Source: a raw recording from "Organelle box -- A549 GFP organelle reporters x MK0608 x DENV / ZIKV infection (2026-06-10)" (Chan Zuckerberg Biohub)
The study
Live human A549 lung adenocarcinoma cells carrying one GFP organelle marker and one mCherry virus reporter are filmed with or without dengue or Zika infection, with MK-0608 (an inhibitor of viral genome replication) or its solvent DMSO. The collection allows organelles and infection reporters to be compared across these conditions.

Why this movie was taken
It is one of 15 fields from well D3 (dengue virus plus 30 uM MK-0608); nobody chose it for what it shows. Top left: GFP-G3BP1, a stress granule marker (maximum projection, which may not span the whole cell depth). Top right: label-free phase, one plane. Bottom left: mCherry pAL40, a DENV infection sensor. Bottom right: merge, GFP green and mCherry magenta. From general knowledge, not the record, such sensors are anchored in the endoplasmic reticulum and move into the nucleus once cut by the viral protease. Four frames, at 0, 6, 12 and 18 h after the first; filming began a few hours after virus was added, exact delay and dose not given. 0.352 µm per pixel. Gamma 0.7, fixed contrast; bright parts can saturate. No bleaching, drift or focus correction. Cells can move, divide or detach unseen between frames.

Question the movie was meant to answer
In dengue-exposed cells given MK-0608, do the distributions of G3BP1 and the infection sensor change over 18 h, and if so when and in which cells?

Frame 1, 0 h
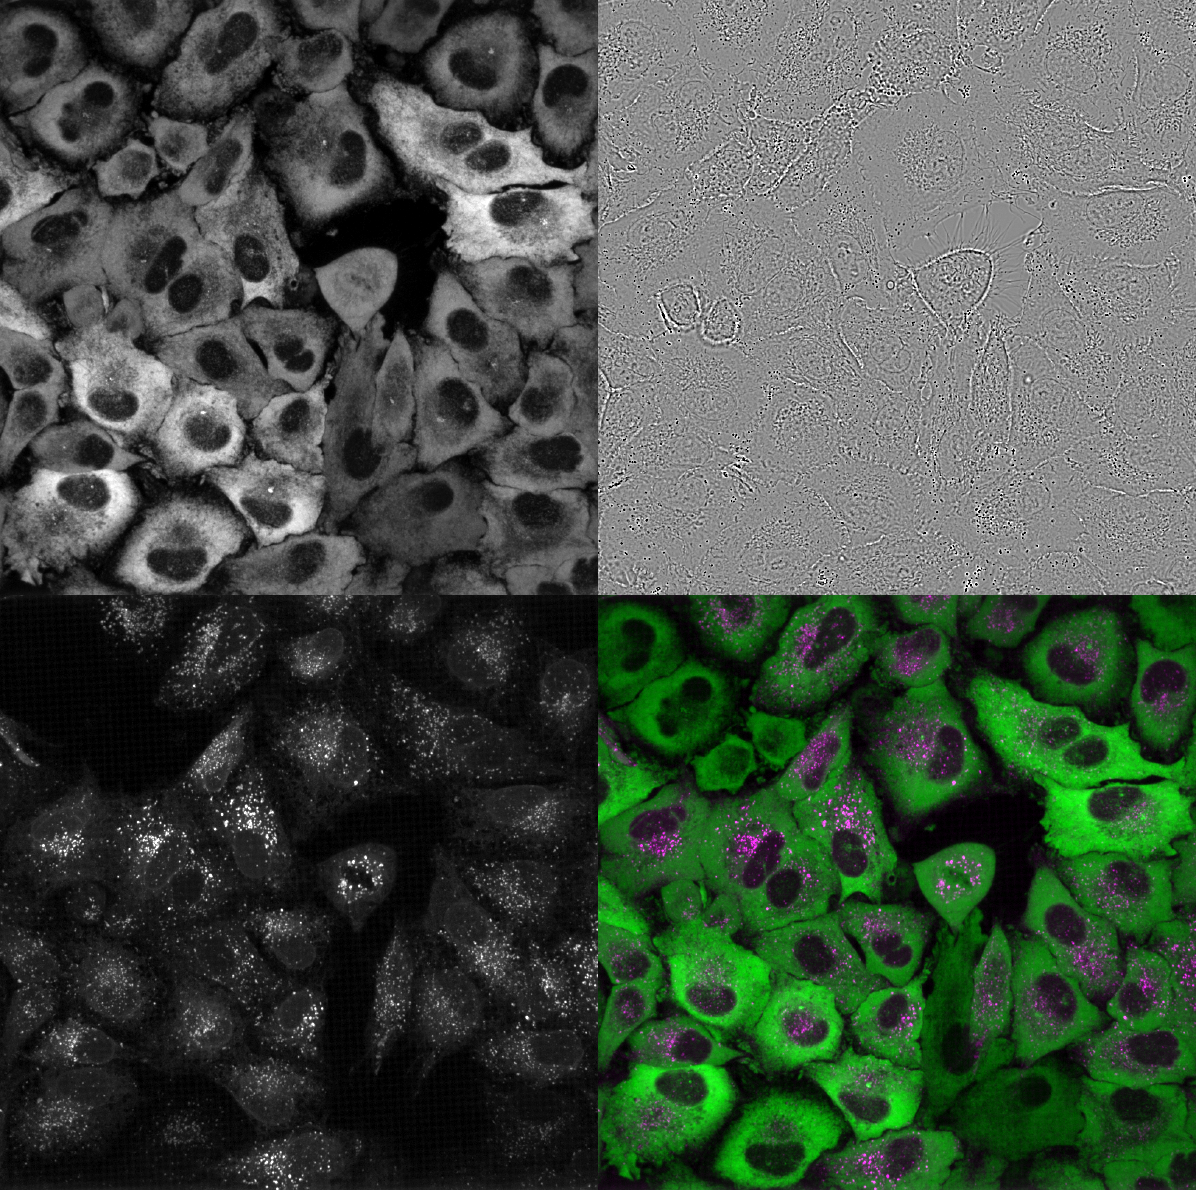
These are A549 lung epithelial cells in a nearly confluent layer, exposed to dengue virus a few hours earlier. Dengue releases its RNA into the cytoplasm, translates it at the endoplasmic reticulum and copies it there; MK-0608 should block the copying, limiting the viral protease made. G3BP1 is an RNA-binding protein that condenses with stalled mRNAs into stress granules when translation initiation is inhibited. The sensor, as generally designed, stays at the ER until the protease frees its mCherry to enter the nucleus. The movie therefore asks whether protease activity or a stress response emerges despite the drug.

At this point neither is evident. G3BP1 is spread through the cytoplasm and largely excluded from interphase nuclei; a few cells hold one or two bright specks, too few to indicate a typical stress-granule response. The sensor leaves nuclei dark or faint. Its brightest signal is perinuclear puncta, perhaps mCherry accumulating in lysosomes, but more than half of it is a fine cytoplasmic haze that also outlines some nuclei, as an uncut ER-anchored pool should. Uninfected fields look the same. Several cells, including some at the upper left, have little or no sensor and cannot report infection well.

The layer is also proliferating: beside the gap, a cell held by retraction fibres has G3BP1 throughout and a sensor-free central bar, probably metaphase chromosomes. The small rounded pair to its left may be new daughters.

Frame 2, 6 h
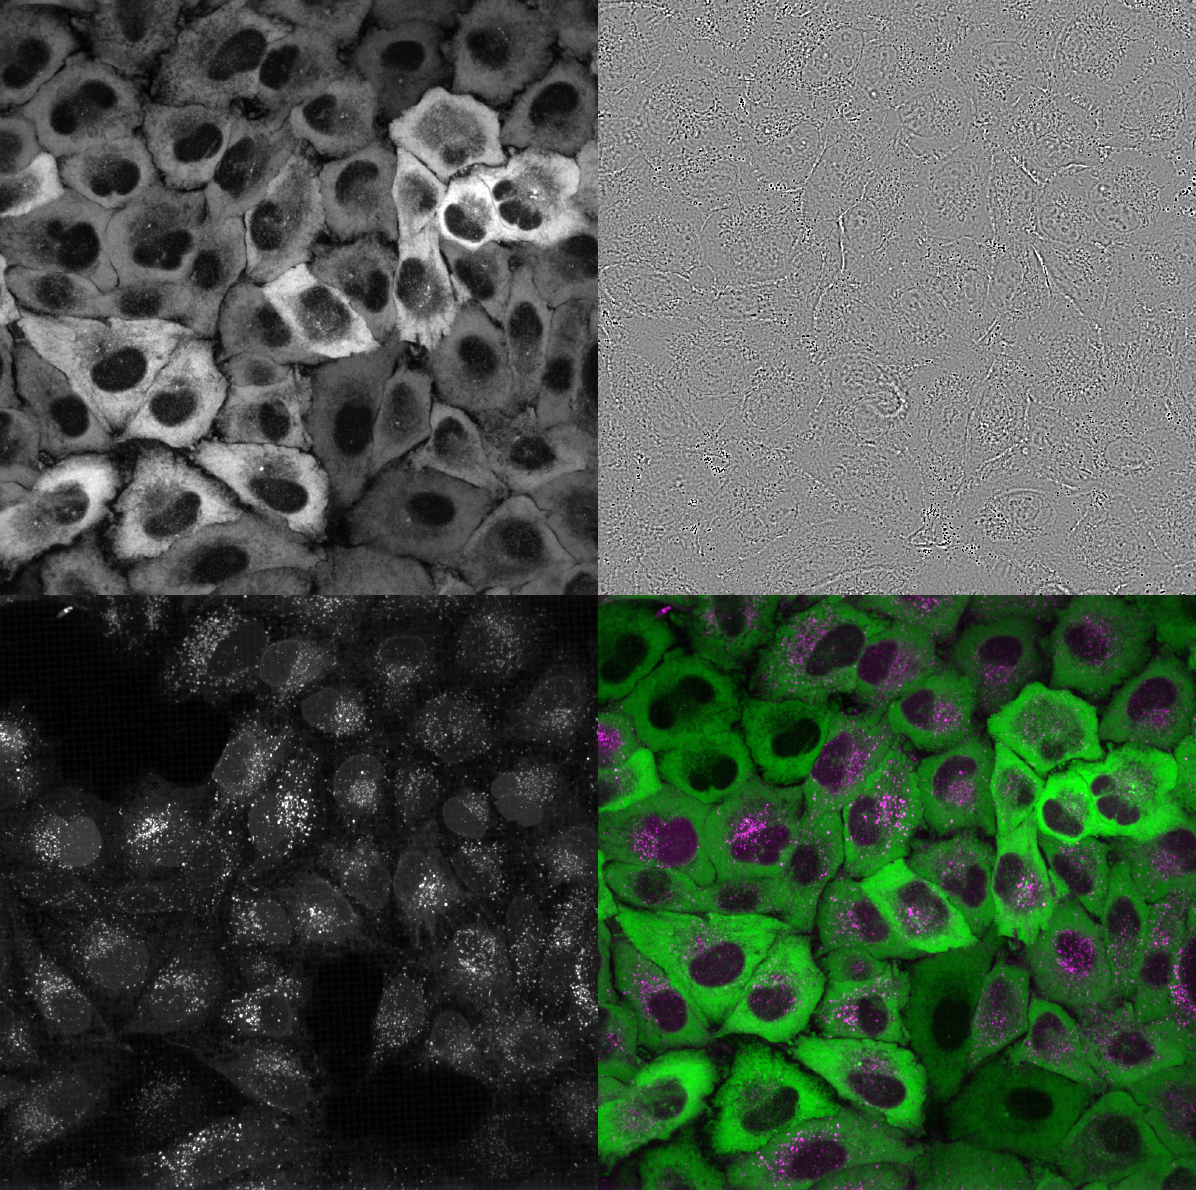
Some cells now carry more sensor in their nuclei, the first hint of cleavage. In a cell at the left of the layer, and in several near the top and right, mCherry fills the nucleus evenly, two to three times above the surrounding cytoplasm, while the perinuclear puncta remain. They are few, roughly one in seven of the sensor-expressing nuclei that could be scored, against about one in fourteen called filled in uninfected fields at this time, so individual cells are more convincing than the count. In two dengue fields without the drug, most scored nuclei have already filled, which suggests that MK-0608 is holding cleavage back. Low protease activity could still do what is seen here: incoming dengue genomes can be translated before any copying, so the drug need not abolish protease. A similar ER-anchored reporter begins to move into nuclei about 8 h after dengue infection (PMC9640912). Cells lacking sensor still cannot report.

G3BP1 stays diffuse and outside nuclei, with only isolated specks or small perinuclear clusters, so whatever is happening has not triggered a general stress-granule response at this time point.

The layer remains healthy. Cells have closed the gap and the metaphase-like cell is no longer rounded, so it probably divided unseen. Two small flattened cells lie about where the rounded pair was, supporting the idea that they were daughters.

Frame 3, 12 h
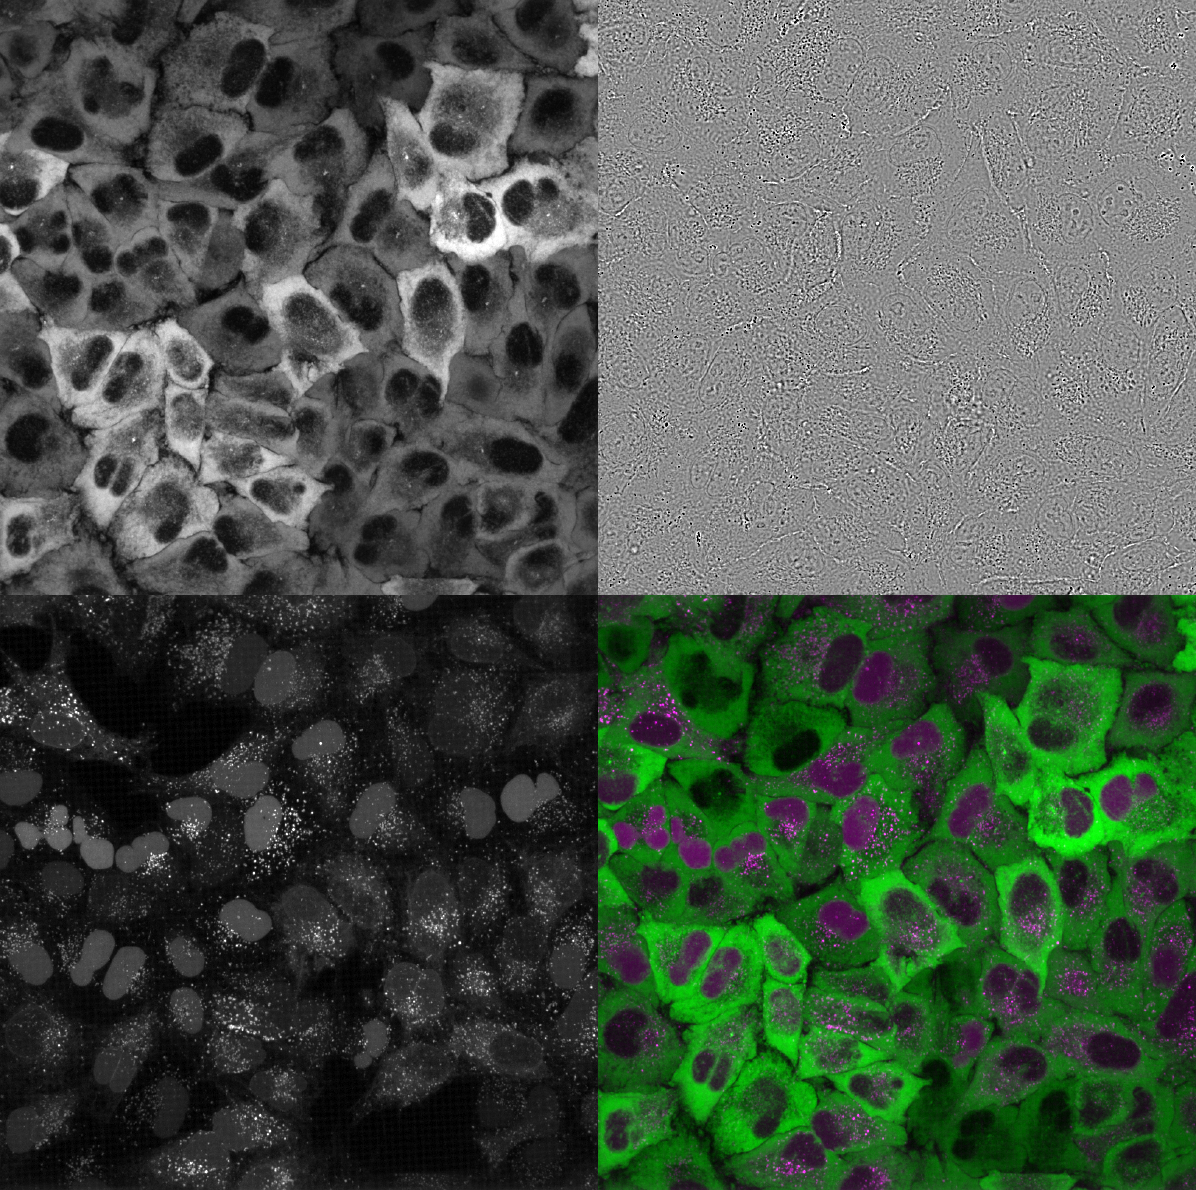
The suspected sensor cleavage has become much clearer: mCherry now fills about half of the scored sensor-expressing nuclei, evenly and well above the surrounding cytoplasm. This includes the bilobed nucleus of a G3BP1-bright cell at the right, and a nucleus near the top that was only faintly filled at 6 h. Other nuclei remain dim, so the response is cell-specific and not a uniform drift in signal. Dengue protease is the likeliest cause: uninfected cells, with or without the same drug, still show almost no nuclear filling at this time, which argues against spontaneous leakage. In dengue fields without the drug nearly all scored nuclei have filled, so MK-0608 probably slows cleavage without preventing it. The protease could come from incoming genomes or from copying that escapes the drug. Sensor-poor cells at the upper left stay uninformative.

G3BP1 remains diffuse with isolated specks, even in cells with strong nuclear mCherry, so they show no stress-granule response at this time. In Huh7 cells dengue suppresses granule assembly (PMC5225315), but here there may simply be too little stress.

The layer is still crowding. Two large G3BP1-bright cells at the left appear to have become four smaller ones, probably by unseen divisions. Above them, sensor-positive nuclei are lobed or multiple; such nuclei are also common in uninfected fields, so infection need not be the cause.

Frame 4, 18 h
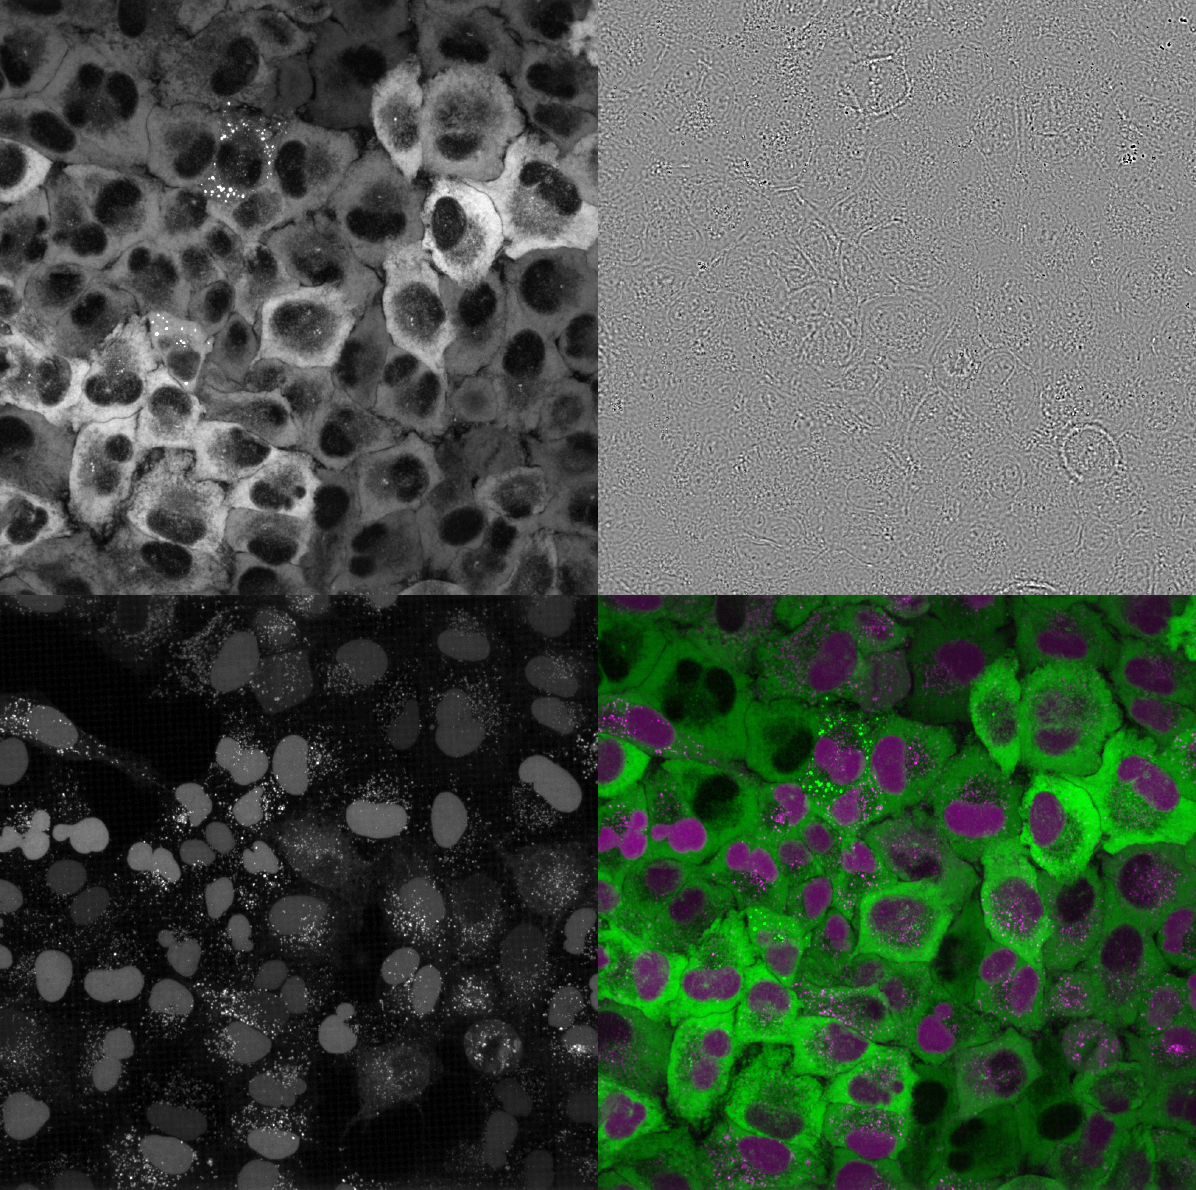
A few cells have now mounted what looks like a true stress-granule response. In one cell near the top of the layer, G3BP1 has condensed into dozens of bright cytoplasmic granules, mostly just under 1 µm across, around a bilobed nucleus; a second, at the upper edge of the G3BP1-bright cluster, has about 15 in a still-diffuse cytoplasm. The first is probably the bilobed cell whose nucleus already held sensor at 12 h while its G3BP1 was diffuse, so cleavage seems to have come first there. Viral RNA activating PKR, which can stall translation, is a plausible trigger, although in dengue-infected Huh7 cells PKR activation produced neither eIF2α phosphorylation nor granules (PMC5225315). The first cell's nuclear mCherry is among the strongest and the second's is middling; other cells as bright keep G3BP1 diffuse, so cleavage alone does not predict granules. Earlier, transient granules could have fallen between frames: in another field of this well, a giant cell's granules at 12 h had dissolved by 18 h.

Nuclear sensor has also spread to most sensor-expressing cells, about nine in ten of those scored, including several along the top and right and the puncta-rich cell at the upper left. Uninfected cells still show almost none, so protease activity very probably persists despite MK-0608. Two rounded cells in phase have G3BP1 throughout and a central bar, probably metaphase chromosomes; in the upper one mCherry is spread through the whole cell, as expected for freed sensor once the nuclear envelope opens.

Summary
Dengue RNA is translated at the ER, and the viral protease should cut the sensor there so that its mCherry enters the nucleus. MK-0608 should block genome copying and so limit protease. G3BP1 reports a separate response, condensing when translation initiation stalls.

At 0 h the sensor lay in a diffuse ER-like pool and bright perinuclear puncta, nuclei were dim and G3BP1 was diffuse. Of the sensor-expressing nuclei that could be scored, about 3% were filled at 0 h, 15% at 6 h, 49% at 12 h and 92% at 18 h, though unequally bright. Two uninfected fields, one with MK-0608 and one with DMSO, stayed at 0 to 8% throughout. Viral protease is therefore the likeliest cause, made from incoming genomes or from copying that escaped the drug; spontaneous leakage is now unlikely.

G3BP1 stayed diffuse apart from isolated specks until 18 h, when one cell had dozens of granules and another about 15. Meanwhile the layer became denser with smaller cells, so the drug and virus did not stop proliferation. Two round cells at 18 h, with G3BP1 throughout and a central chromosome-like bar, are probably in metaphase.

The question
Yes for the sensor, rarely for G3BP1. The sensor redistributes: a few nuclei at 6 h, about half at 12 h and most at 18 h, including along the top, the right and in the left-hand cluster. Sensor-poor cells at the upper left cannot report. G3BP1 changes only at 18 h and only in two clear cases, one near the top of the layer and one at the edge of the G3BP1-bright cluster. Both have nuclear sensor, but most sensor-positive cells lack granules. In two dengue fields with DMSO, 66 to 88% of scored nuclei were filled by 6 h and over 90% by 12 h; a second dengue field with MK-0608 reached 31% at 12 h and 70% at 18 h. MK-0608 thus seems to delay cleavage by roughly 6 h without preventing it. Each condition rests on one or two fields from a single well, so the size of the delay is provisional. Six-hour gaps could also hide transient granules.

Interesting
1. Granules are rare, infection-linked and can be brief. No cell in the two uninfected fields formed them, but all four dengue fields examined had a few such cells. In another field of the same drug-treated well, a giant cell packed with granules at 12 h had dispersed them by 18 h, so single frames undercount responders. Granule-forming cells may hold more double-stranded viral RNA or activate PKR more strongly; that is a guess, since in Huh7 cells dengue activated PKR without granules (PMC5225315). Filming every 10 to 15 minutes, then staining the same cells for dsRNA and phosphorylated eIF2α, with and without PKR, would test it.

2. Lobed or multiple nuclei are common, most strikingly in the sensor-positive left-hand group from 12 h. By eye they are also common in uninfected fields with drug or with DMSO, so neither infection nor MK-0608 is needed and A549 background is the likelier explanation. Scoring nuclei with a DNA marker would show whether infection adds to it.

3. As nuclei fill, the diffuse cytoplasmic sensor drains while the puncta remain. Around filled nuclei it fell by about half from 12 to 18 h, and further in the dengue fields with DMSO, but did not fall in uninfected fields. This favours cleavage of an existing ER pool over rising expression or a focus change, with moderate confidence, and suggests the puncta are a separate, protease-inaccessible store. A protease-resistant sensor and a blot for the cut fragment would test it.

